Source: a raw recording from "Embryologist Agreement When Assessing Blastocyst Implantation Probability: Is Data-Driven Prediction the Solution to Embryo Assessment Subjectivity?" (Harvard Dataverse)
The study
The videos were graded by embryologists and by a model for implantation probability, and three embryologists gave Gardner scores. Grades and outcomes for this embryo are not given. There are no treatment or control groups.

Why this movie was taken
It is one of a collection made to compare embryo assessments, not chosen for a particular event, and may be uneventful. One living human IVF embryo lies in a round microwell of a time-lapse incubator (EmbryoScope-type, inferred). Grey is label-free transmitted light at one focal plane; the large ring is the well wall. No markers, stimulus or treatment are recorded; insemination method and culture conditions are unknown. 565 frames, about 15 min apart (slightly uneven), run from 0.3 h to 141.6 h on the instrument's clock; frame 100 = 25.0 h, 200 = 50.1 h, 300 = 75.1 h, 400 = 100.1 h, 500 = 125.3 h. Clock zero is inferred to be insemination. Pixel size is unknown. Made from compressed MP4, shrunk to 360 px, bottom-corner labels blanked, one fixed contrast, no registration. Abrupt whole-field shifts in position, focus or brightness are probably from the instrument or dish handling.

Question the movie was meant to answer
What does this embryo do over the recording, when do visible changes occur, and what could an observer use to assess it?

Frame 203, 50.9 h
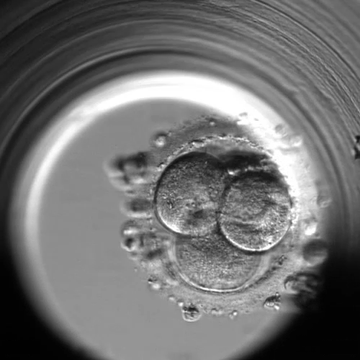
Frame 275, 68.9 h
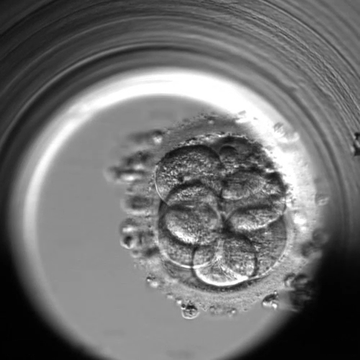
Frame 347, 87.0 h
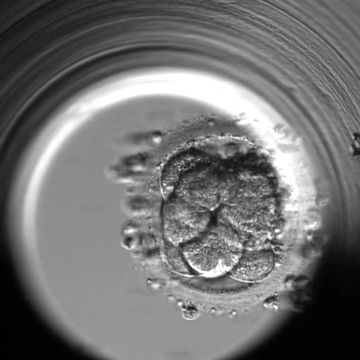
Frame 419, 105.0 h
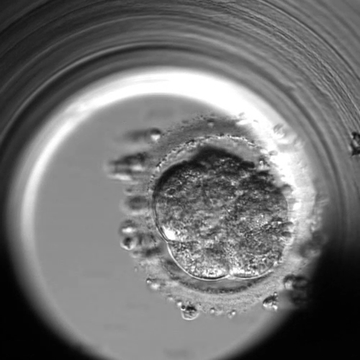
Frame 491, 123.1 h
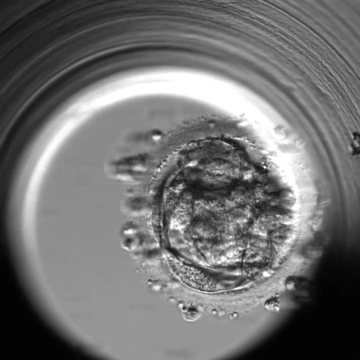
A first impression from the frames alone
Nearly complete compaction reverses within about an hour, then the embryo recompacts and takes back a cell that had become a separate sphere. Seen: borders fade from 78-84 h and the mass is nearly smooth by 85-86 h. At 87.0 h cells meet round a star-shaped cleft. At 89.0 h the embryo is strongly lobed with one almost detached sphere, and by 93.0 h it is a smooth mass again. Known: mitotic rounding can weaken cell contacts. Inference: the embryo compacts before its fourth cleavage, divides through a temporary loss of contacts, and recovers an almost excluded cell. This bears on whether aneuploid or poorly adhesive cells are sorted out or rescued.

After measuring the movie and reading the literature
Embryo loosens to divide, then packs together again
One human embryo of about eight cells packed into a nearly smooth ball, came apart into rounded cells for about four hours at what looks like its next division, and packed together again, apparently taking back one cell that had almost separated; such loosening and repacking has already been counted in most morulae of a published clinical series.

Not testable here: mitosis directly, a full cell count, adhesion, and ploidy. The movie has one focal plane and no markers. What follows is one episode in one embryo.

Human embryos flatten their cells together into a morula on about day 3 to 4. Here that step happens, partly relapses and happens again. From about 70 to 85 h the embryo shows about eight cells and no obvious new division. Borders fade until 86.0 h, when the mass is nearly smooth, with a lower-right junction and an upper notch still open. At 86.5 h one flank cell rounds; at 87.0 h cells meet round a star-shaped cleft; from 87.5 to 90 h the embryo is a cluster of rounded cells. By 92.5 h it is one smooth mass.

The relapse is real. Edge strength goes 4.51, 5.75, 4.36 with frame-to-frame scatter of 0.11, at three of three scales and in both halves of the embryo. The well is stable and a control region flat. A single plane could still exaggerate smoothness. The peak stays below the 7.0 seen before compaction, so the loosening was not complete.

Size points to division. Three usable fits before give 1/7 to 1/9 of zygote volume. Afterwards three of four cells, including the near-sphere, are about 1/16, and one is intermediate at 1/11. The upper-left cell itself goes from 1/7.9 to 1/14.7. A near-synchronous fourth cleavage is therefore the best explanation (inference, about 85%). Between 360 and 369 the sphere flattens smoothly onto the mass, and no large sphere is seen later, so it probably joined (about 85%). The embryo becomes an expanded blastocyst; the cell's descendants cannot be followed.

The first reader's sequence is right, with two corrections: compaction was incomplete in this plane, and the cell was never clearly free. The suggested link to sorting or rescue of aneuploid cells has no evidence here.

Of three other movies, one shows a partial, later opening of clefts; none shows the full cycle, and two are too fragmented to judge well.

The event is documented. PMC9883889 uses the same definitions, including reintegration, and reports both steps in 168 of 281 morulae, 28.5% of those with associated division. It also says decompaction was not predominantly tied to division, which keeps the non-mitotic rival alive. The dataset record does not mention the event, and its paper could not be found. What is left as new is one example with timings and cell sizes.

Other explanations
1. Loosening without division (contractile or stress relapse), about 12%. For: PMC9883889 says decompaction was not predominantly associated with cell division; 1 of 4 measured cells is not clearly halved. Against: 3 of 4 are halved in volume.
2. Focus, drift or handling artefact, under 2%. Against: stable well and control region; effect present at three scales and in both halves.
3. The sphere was not taken back but hidden above or below the mass, about 12%. Against: continuous flattening. Cannot be closed without a focal stack.
4. The mass was never compact and only looked flat in this plane: partly true, since a junction and a notch persist at 343. Edge strength falling to the later morula level (4.51 against 4.36) argues against it as the whole story.

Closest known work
PMC9883889 (opened) is the nearest: EmbryoScope, 15 min, 5-7 focal planes, 349 embryos. It defines decompaction as independent blastomeres seen after earlier compaction, and re-compaction as their reintegration into the morula. 168 of 281 morulae (59.8%) did both, 82.2% of those once; 28.5% of the 168 had decompaction associated with further cell division; about a third compacted with ten or fewer cells. Same: the whole sequence, including taking cells back and the link to division. Left as new here: only one embryo's time course and cell sizes, which I did not see in the passages read.
PMC7571684 (opened): follows marked blastomeres through the fourth division to ICM or trophectoderm; no text match for compaction.
PMC10772106 (opened): incomplete compaction and ploidy; no match for decompaction.
PMC2781390 (not opened, abstract): divisions of compacted eight-cell mouse embryos.
PMC7132200 (not opened, abstract): E-cadherin is downregulated as fly epithelial cells round for mitosis; an analogy only.

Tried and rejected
Automatic circle search locked onto wrong edges and was discarded; circles through hand-picked points replaced it. The circle for the upper-left cell at frame 309 fitted badly and is not used. Local-SD segmentation did not separate the embryo from the zona, so no outline solidity was measured. Edge strength as a cross-movie test was uninformative in fragmented embryos. Searches for compaction mechanics and compaction-initiation papers did not find the papers sought. Not run: a full cell count, not possible in one plane.

